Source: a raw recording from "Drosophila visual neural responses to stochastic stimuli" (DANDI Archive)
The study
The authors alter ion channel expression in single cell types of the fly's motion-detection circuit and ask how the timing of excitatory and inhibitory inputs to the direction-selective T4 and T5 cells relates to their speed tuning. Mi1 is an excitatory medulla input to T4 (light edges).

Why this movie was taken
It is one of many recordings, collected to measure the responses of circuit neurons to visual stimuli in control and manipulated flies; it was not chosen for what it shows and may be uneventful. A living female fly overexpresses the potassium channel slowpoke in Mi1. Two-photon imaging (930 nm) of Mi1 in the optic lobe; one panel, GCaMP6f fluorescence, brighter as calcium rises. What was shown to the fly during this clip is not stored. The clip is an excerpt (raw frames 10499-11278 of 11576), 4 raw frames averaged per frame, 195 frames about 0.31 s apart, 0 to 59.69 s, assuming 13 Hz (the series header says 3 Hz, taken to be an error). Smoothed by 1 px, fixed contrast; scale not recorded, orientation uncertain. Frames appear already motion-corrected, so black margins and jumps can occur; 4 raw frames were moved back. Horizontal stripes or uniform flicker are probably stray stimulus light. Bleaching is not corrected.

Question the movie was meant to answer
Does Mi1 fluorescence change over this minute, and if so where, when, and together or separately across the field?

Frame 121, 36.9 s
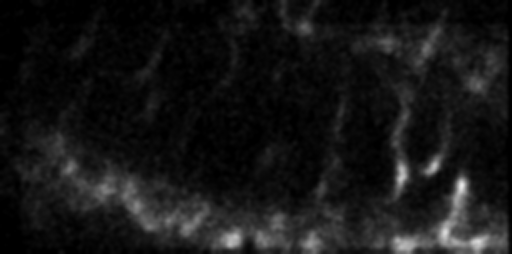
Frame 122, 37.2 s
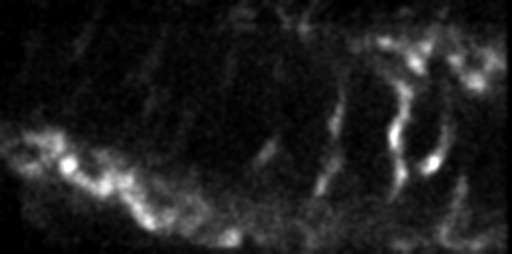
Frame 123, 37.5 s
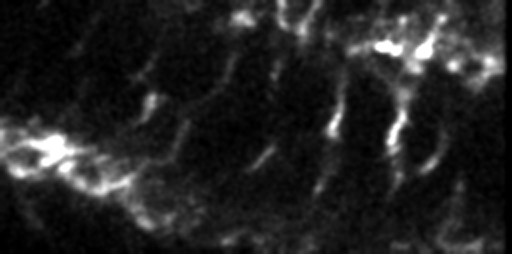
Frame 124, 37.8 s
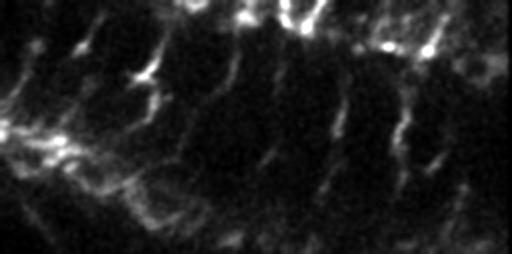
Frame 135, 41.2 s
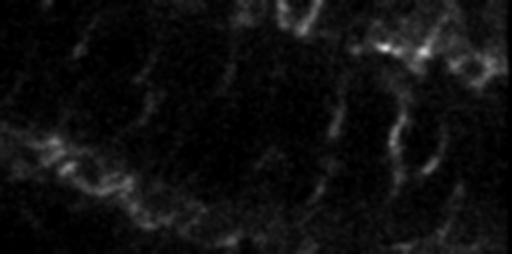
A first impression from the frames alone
Three ordered passages of Mi1 calcium activity, two in opposite order, with almost no stray display light. Seen: at 36.3-38.2 s activity runs from the edge neurite's foot through the band and near neurites to the far neurites; at 48.6-49.8 s it runs from far neurites to that foot; at 56.0-57.5 s it runs far to near along both layers. Each arbor brightens several-fold along its usual outline and dims as the next one rises. Known: Mi1 is retinotopic and ON-responsive. Inference: bright edges or bars moved across the view in different directions. Activity linked to arousal or movement remains possible, because the stimulus is not stored and stray light does not mark the events.

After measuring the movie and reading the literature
Activity sweeps in fly visual neurons, three orders
In one fly, patches of light-sensing relay neurons lit up one after another three times in different orders, most likely (though the display record is missing) because bright edges crossed a dark screen in different directions.

What is untested comes first. The stimulus record is missing, there is no behavioural recording, and the only other clip with the same dark display block ends before the events would be due. The cause is therefore inferred from one fly and three events.

Mi1 neurons tile the medulla, one per column, and each column views its own small patch of the world. A bright border crossing the view should light the columns in sequence, and in another sequence when its direction changes.

The sequences are real. All 15 regions measured brightened in all three passages, by a median of about four-fold. The first passage runs from the lower right edge at 36.5 s to the far-left neurites at 37.9 s; the second runs from 48.5 to 49.7 s in the reverse order. The rank correlation between them is -0.95, or -0.94 without the region on the frame edge. The third runs from far left to upper right between 56.1 and 57.4 s. Its tissue direction differs from the second by about 55 degrees, but its order alone is only weakly distinct, so a third direction is likely rather than proven.

One measurement tempers this. Planes fitted to peak times in quiet dark windows never explained more than 58% of the variance, against 74-89% for the passages. Windows in the earlier flickering part, however, reached 78%, above the second passage. A good plane fit is thus not unique; the reversal of order and the brief rise of every region carry the argument.

The dark block itself is scripted. The background flicker before it matches that of a second fly exactly at the lag which aligns their display drops (r about 0.66, next-best lag 0.37), and no other movie exceeds 0.40. The drops fall at almost the same raw frame. All three passages lie in the block that follows.

I infer moving bright edges. After the first two passages, 13 and 14 of 15 regions stay above their earlier level for some seconds, as an edge that leaves the screen lit would cause, although slow decay could do so too. Arousal or self-movement should not reverse the order. Successive local flashes cannot be excluded at 0.31 s per frame. Frame averaging and line scanning cannot produce reversing delays over a second; registration may alter the size of the signal at the edge. Dark gaps brighten with their neighbours, pointing to out-of-focus Mi1 signal, but faint display light is not excluded.

The finding is ordinary. Mi1's ON response and compact receptive field are published, and the nearest paper opened begins T4/T5 recordings with edges in four directions (PMC13211874). The source paper could not be opened; its abstract does not mention sweeps. Nothing here bears on slowpoke.

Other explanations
1. Spontaneous, arousal- or movement-linked activity: about 5%. For: no stimulus or behaviour record; small image shifts near 36.9 and 49.8 s. Against: a global rise should not reverse order between events; the events fall in the scripted dark block. Not tested in darkness. 
2. Successive local flashes or another non-moving ON pattern: about 4%. Averaging to 0.31 s cannot fully separate this from smooth motion. 
3. Motion or focus artefact: about 1%. Shifts of at most 4.5 px against rises of 1.8- to 6.8-fold along unchanged outlines; the reversed order survives without the frame-edge foot. 
4. Stray display light: under 1%. The signal follows arbors and moves between columns. 
Excerpting and processing: averaging four raw frames blurs timing but adds no order of over a second; line scanning acts within one raw frame (about 0.08 s) and has a fixed direction, so it cannot reverse. The registration moved back 4 raw frames and left a black margin near frame 121; it may alter the size of the edge signal. The excerpt hides the rest of the block, so the full set of directions is unknown. 
An effect of slowpoke is not testable: the 1 control clip lacks this block.

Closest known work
PMC13211874 (opened) is the nearest. Same: two-photon GCaMP6f imaging of Mi1, a transient ON response followed by a sustained plateau to flashes, and compact receptive fields with a fast ON part. Its Methods show ON and OFF edges in four directions at 20 deg/s at the start of T4/T5 recordings for choosing regions; Mi1 regions there were chosen by hand and Mi1 was shown flashes and noise. Differs: no sweep across the Mi1 array in the passages read. 
PMC10673857 (opened, passages): Mi1 calcium responses to expanding UV discs; no timing map across columns in the passages read. 
PMC5582866 (opened, passages): states that the optic lobe is columnar and retinotopic; records T4/T5. 
PMC8371135 and PMC7485980 were opened and were not relevant. PMC4243710 could not be opened. 
What is left as new: only the unremarkable sight of the order in single passages; it is predicted by known ON responses and retinotopy.

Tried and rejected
Stripe power as a sign of display light: small, mixed with arbor structure, not used. Position shuffling as a null for the plane fit: too lax, replaced by sliding windows, where B falls within the flicker-block range. Rank order alone as proof that C is a third direction: not sufficient (rho 0.51 with B, p 0.049; -0.29 with A, p 0.29). Peak-time maps A-B -0.64, B-C 0.38, A-C -0.27. Sweeps in the five other movies: none comparable, but the relevant block is absent or cut short.

